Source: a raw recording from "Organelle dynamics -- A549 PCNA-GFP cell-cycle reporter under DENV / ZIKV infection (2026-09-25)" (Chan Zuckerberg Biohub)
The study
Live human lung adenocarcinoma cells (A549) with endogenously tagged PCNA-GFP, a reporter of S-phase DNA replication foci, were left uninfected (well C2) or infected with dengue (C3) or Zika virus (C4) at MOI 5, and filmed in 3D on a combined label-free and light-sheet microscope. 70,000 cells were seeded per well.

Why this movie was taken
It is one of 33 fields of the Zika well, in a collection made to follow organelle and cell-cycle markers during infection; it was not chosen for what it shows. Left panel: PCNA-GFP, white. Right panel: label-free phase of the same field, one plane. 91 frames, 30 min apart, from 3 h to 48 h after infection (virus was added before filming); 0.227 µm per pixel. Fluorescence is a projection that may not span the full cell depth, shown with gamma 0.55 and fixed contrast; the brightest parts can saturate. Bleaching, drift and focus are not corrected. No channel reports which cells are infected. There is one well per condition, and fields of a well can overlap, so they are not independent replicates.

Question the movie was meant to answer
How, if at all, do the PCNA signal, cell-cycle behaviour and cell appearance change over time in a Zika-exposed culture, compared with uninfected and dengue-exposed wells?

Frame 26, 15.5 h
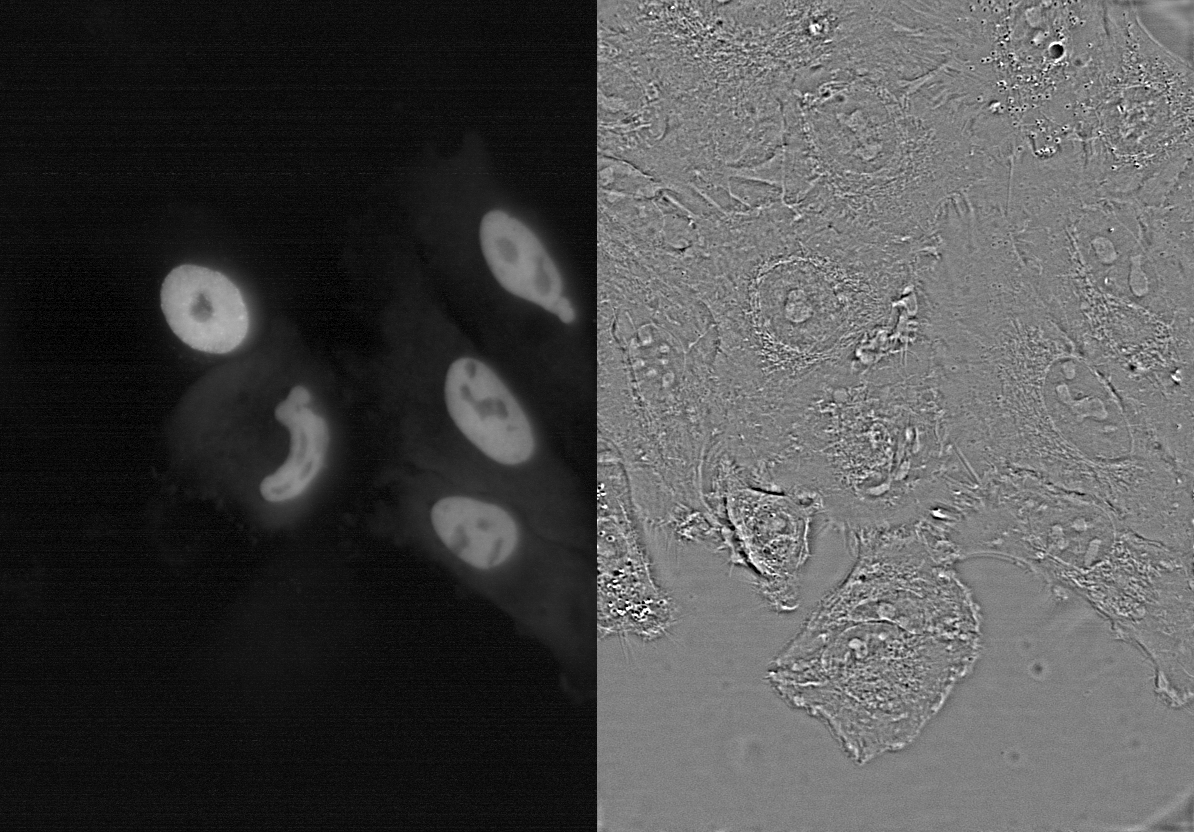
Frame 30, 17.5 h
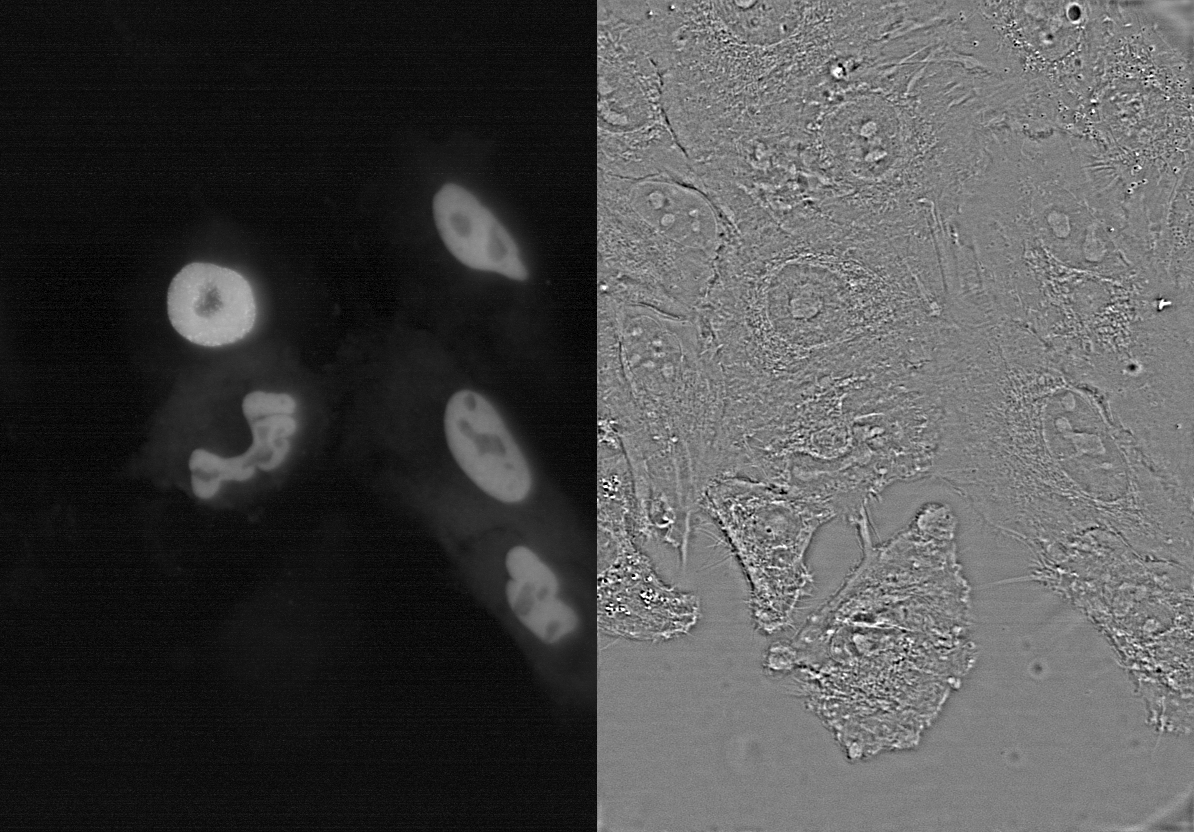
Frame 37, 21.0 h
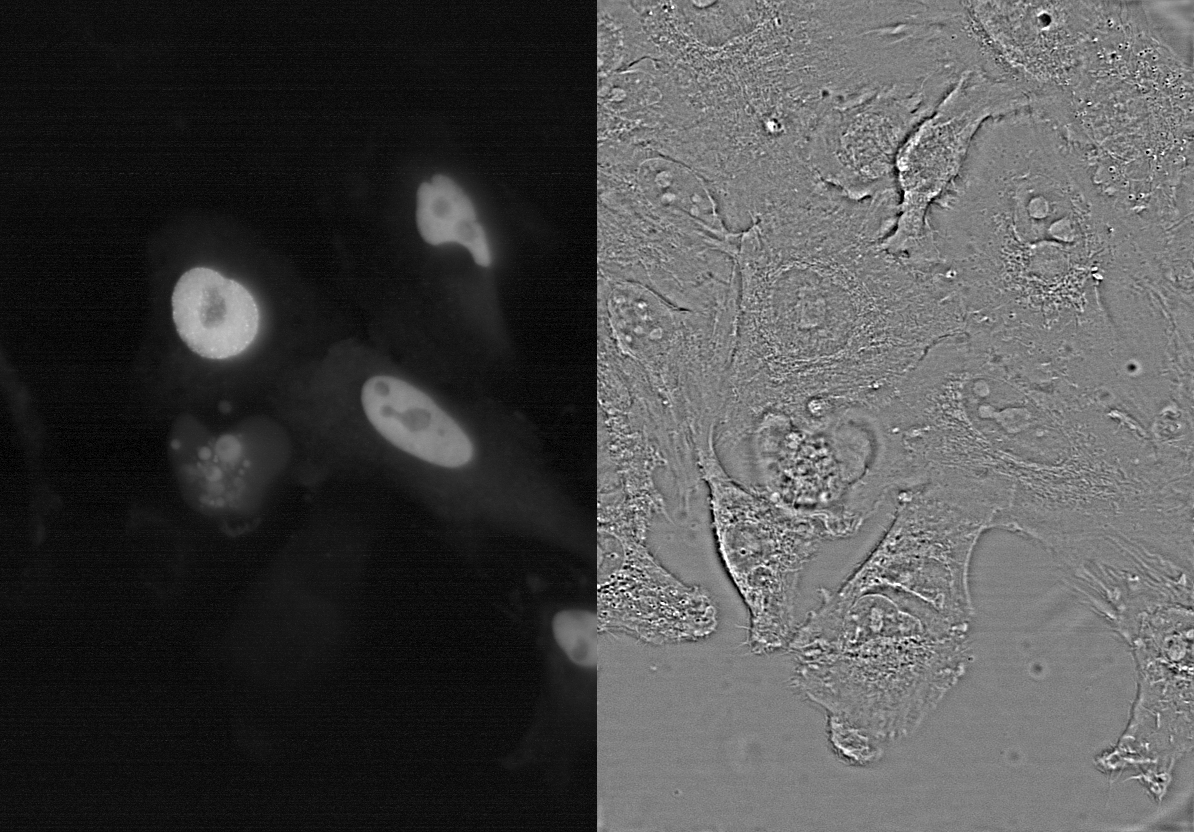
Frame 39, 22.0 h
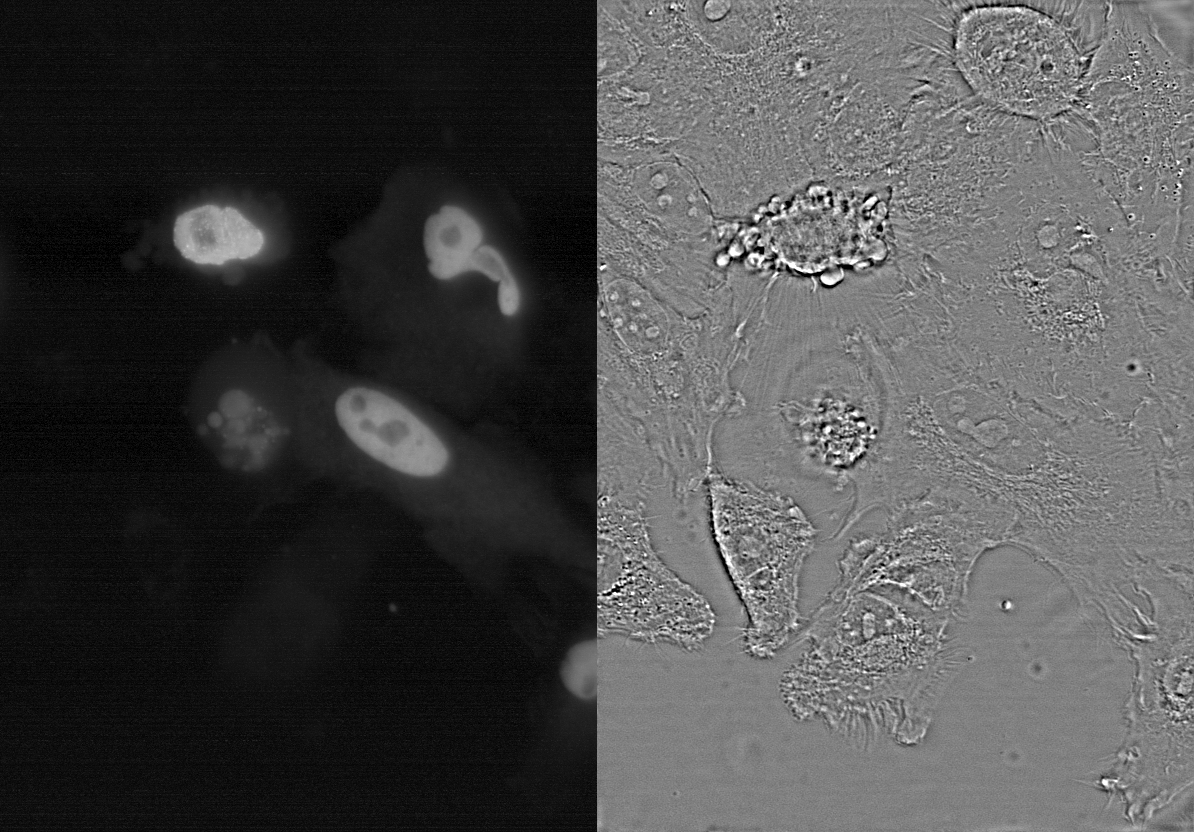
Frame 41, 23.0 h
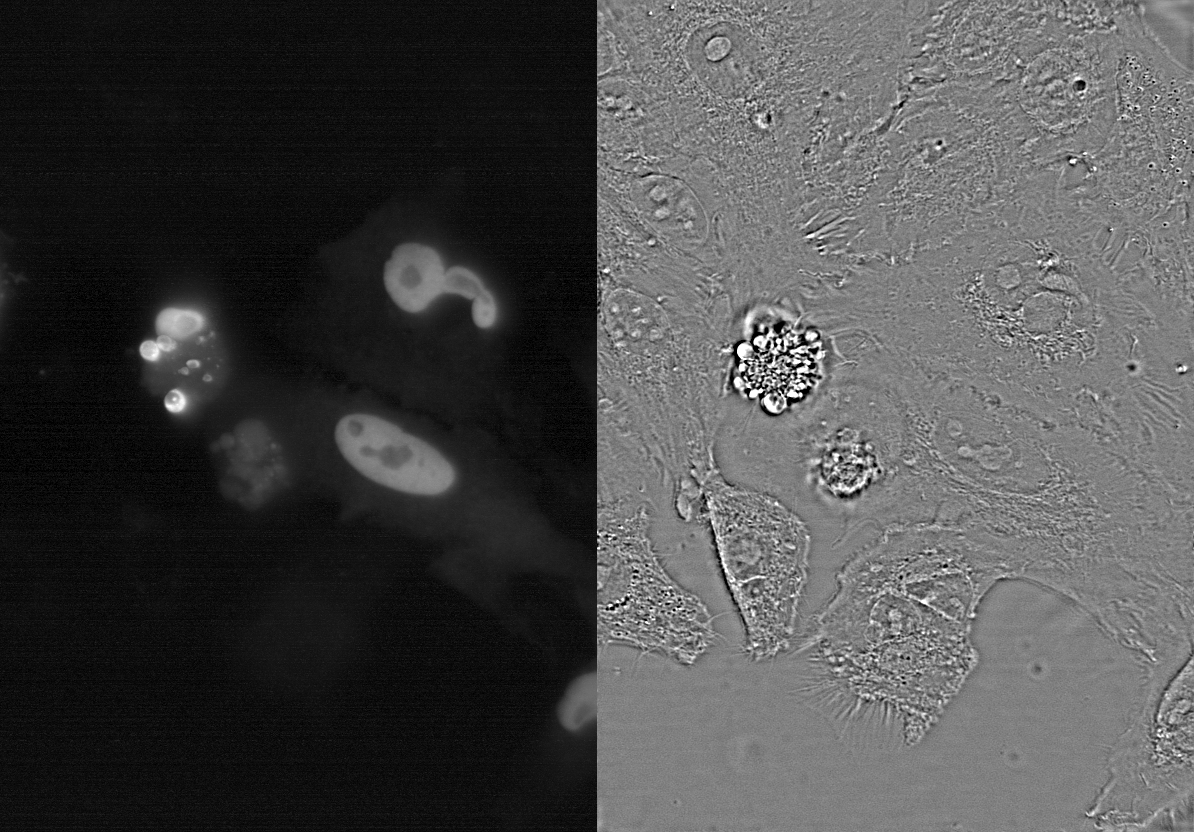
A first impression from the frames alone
Several nuclei wrap around a rounded or granular cytoplasmic zone hours before death. Seen: the left daughter's nucleus is compact just after mitosis, then becomes a crescent and a lobed horseshoe around a granular mass. The uppermost right-hand nucleus bends around a clearer zone ringed by granules. Two upper-left cells have nuclei curved around PCNA-poor zones. All four cells then collapse. Because the daughter's nucleus re-formed compact and was distorted from 14.5 h, its shape was acquired in interphase rather than directly at mitotic exit. Known: Zika reorganises cytoskeleton and ER into perinuclear structures in other studies. Inference: a growing viral factory could indent the nucleus; a centrosome-Golgi cluster or softened lamina could too. The lower-right sister lobed, relaxed and lived another eleven hours, so shape alone does not predict immediate death.

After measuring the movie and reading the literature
Some nuclei bend around probable Zika virus factories
In a few Zika-exposed lung cells the nucleus bends like a bean or horseshoe around a round patch of cytoplasm hours before the cell dies, which resembles the published distortion of nuclei beside Zika virus factories, but no stain here shows virus and bent or lobed nuclei also occur in one uninfected field.

What decides the cause could not be tested: nothing here labels virus, ER, vimentin or centrosomes. The comparison between conditions is also weak. Sustained concave nuclei made up 15 of 45 Zika track fragments, 3 of 8 dengue and 4 of 31 uninfected (p=0.06, fragments not independent), and change from oval to concave was 5 of 45 against 1 of 31 (p=0.39).

The shapes themselves are real. In this Zika field the left daughter leaves mitosis with an oval nucleus (solidity 0.98 at 13.5 h), then folds into a lobed horseshoe (0.63 at 17.5 h) before collapsing at 19.5 h. The granular mass it wraps is already beside it at 13.5 h, so the folding happens in interphase. The uppermost right nucleus grows a tail curved around a smooth disc edged by granules and dies at 28 h. Two upper-left nuclei curve around a rounded zone with roughly 0.3-0.65 of the surrounding PCNA signal and collapse at about 33.5 and 35.5 h.

Zone-wrapping recurs in Zika field 0243, including an arc of lobes around a doughnut-shaped granular body, and in one dengue cell. On a shuffled sheet, only partly blind, I saw a zone in 4 of 15 concave Zika tracks (3 cells), 1 of 3 dengue and 0 of 4 uninfected; Zika field 0199 gave 0 of 5. Most concave Zika nuclei therefore show no recognisable zone. Uninfected field 0350 carries lobed nuclei through division, alive at 48 h, so lobing alone means neither infection nor coming death.

Two automated tests did not help my reading. Phase texture did not separate conditions, and a PCNA ratio was below 1 in 5 of 15 Zika and 2 of 4 uninfected tracks; that ratio missed the plain dark zone of the dengue cell, so it is uninformative.

For the few cells with a visible zone, the replication compartment pressing on the nucleus remains the best inference, at about 0.65. Vimentin or centrosome-Golgi clustering fits the same shape. The link to death is weak: an oval nucleus also dies, at 22 h, the sister relaxes, and most cells in the field die. Projection can exaggerate overlap, but sharp outlines agreeing with phase exclude it as the main cause.

The kind of event is known. PMC8699624 reports that beside the Zika viroplasm the nucleus is typically concave and bean-like. The record has no paper. What is left is a live A549 sequence, including two folded daughter nuclei. Staining at about 18 h with properly blind scoring of zone-facing concavity would settle it.

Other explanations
(a) Centrosome-Golgi or vimentin clustering without a viral compartment: vimentin sits in nuclear concavities, and its loss largely prevents TGF-beta-induced dysmorphia in A549. Fits as well in shape; may coexist with the viral reading. About 0.17 as sole cause. 
(b) Pre-existing dysmorphia of a cancer line: uninfected 0350 has a lobed nucleus from 3 h whose lobing is inherited through division and whose cells are alive at 48 h; it gives concave tracks in 4/16. Explains lobing without a zone, probably including several Zika tracks. About 0.12 for the zone cells. 
(c) Lamina or nuclear-pore damage softening the nucleus: untested, about 0.05. 
(d) Overlying dead cells, crowding or projection overlap: dead cells lie near the upper-left cells but do not coincide with the dark zones; about 0.01.

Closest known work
Nearest: PMC8699624 (opened, passages). Zika in SNB19 astrocytoma cells: mature viroplasm in 79% at 24 h and 23% at 12 h, toroidal in 60%, nucleus 'typically distorted into a concave bean-like shape adjacent to the viroplasm'; dengue 2 forms similar toroidal viroplasms, apparently more slowly. Same: concave nucleus beside a perinuclear ring. Differs: cell line, fixed stained cells for these counts, no time to death. Left as new: only the live A549 sequence. 
PMC13517270 (opened, passages): NS3 alone builds a similar compartment; centrosome at the core in infection; no nuclear shape in passages read. 
PMC10754076 (opened, passages): live ER clusters converge beside the nucleus; motion insensitive to nocodazole; no nuclear shape in passages read. 
PMC11647624 (opened, passages): vimentin at nuclear concavities, including A549; no virus. 
PMC9640912, PMC7708840, PMC7354628: abstract or opening only.

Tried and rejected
Local-threshold segmentation merged cytoplasm and gave false concavity in uninfected cells; its population figures were discarded, only the isolated left-daughter, sister and oval-cell values were kept. Solidity alone as an infection sign: rejected; pooled nuclei <0.93 at 26-37 h were Zika 0.33, 0.71 and 0.49, dengue 0.24, uninfected 0.00 and 0.42. Automated PCNA ratio in the concavity: failed its positive control. Phase texture: did not separate conditions (also inconclusive). Shape as a predictor of death: not supported. The per-track analysis skipped 12 movie-frames at its time limit, and nuclei at image edges or with bright cytoplasm are lost. Time-to-death modelling was not attempted.

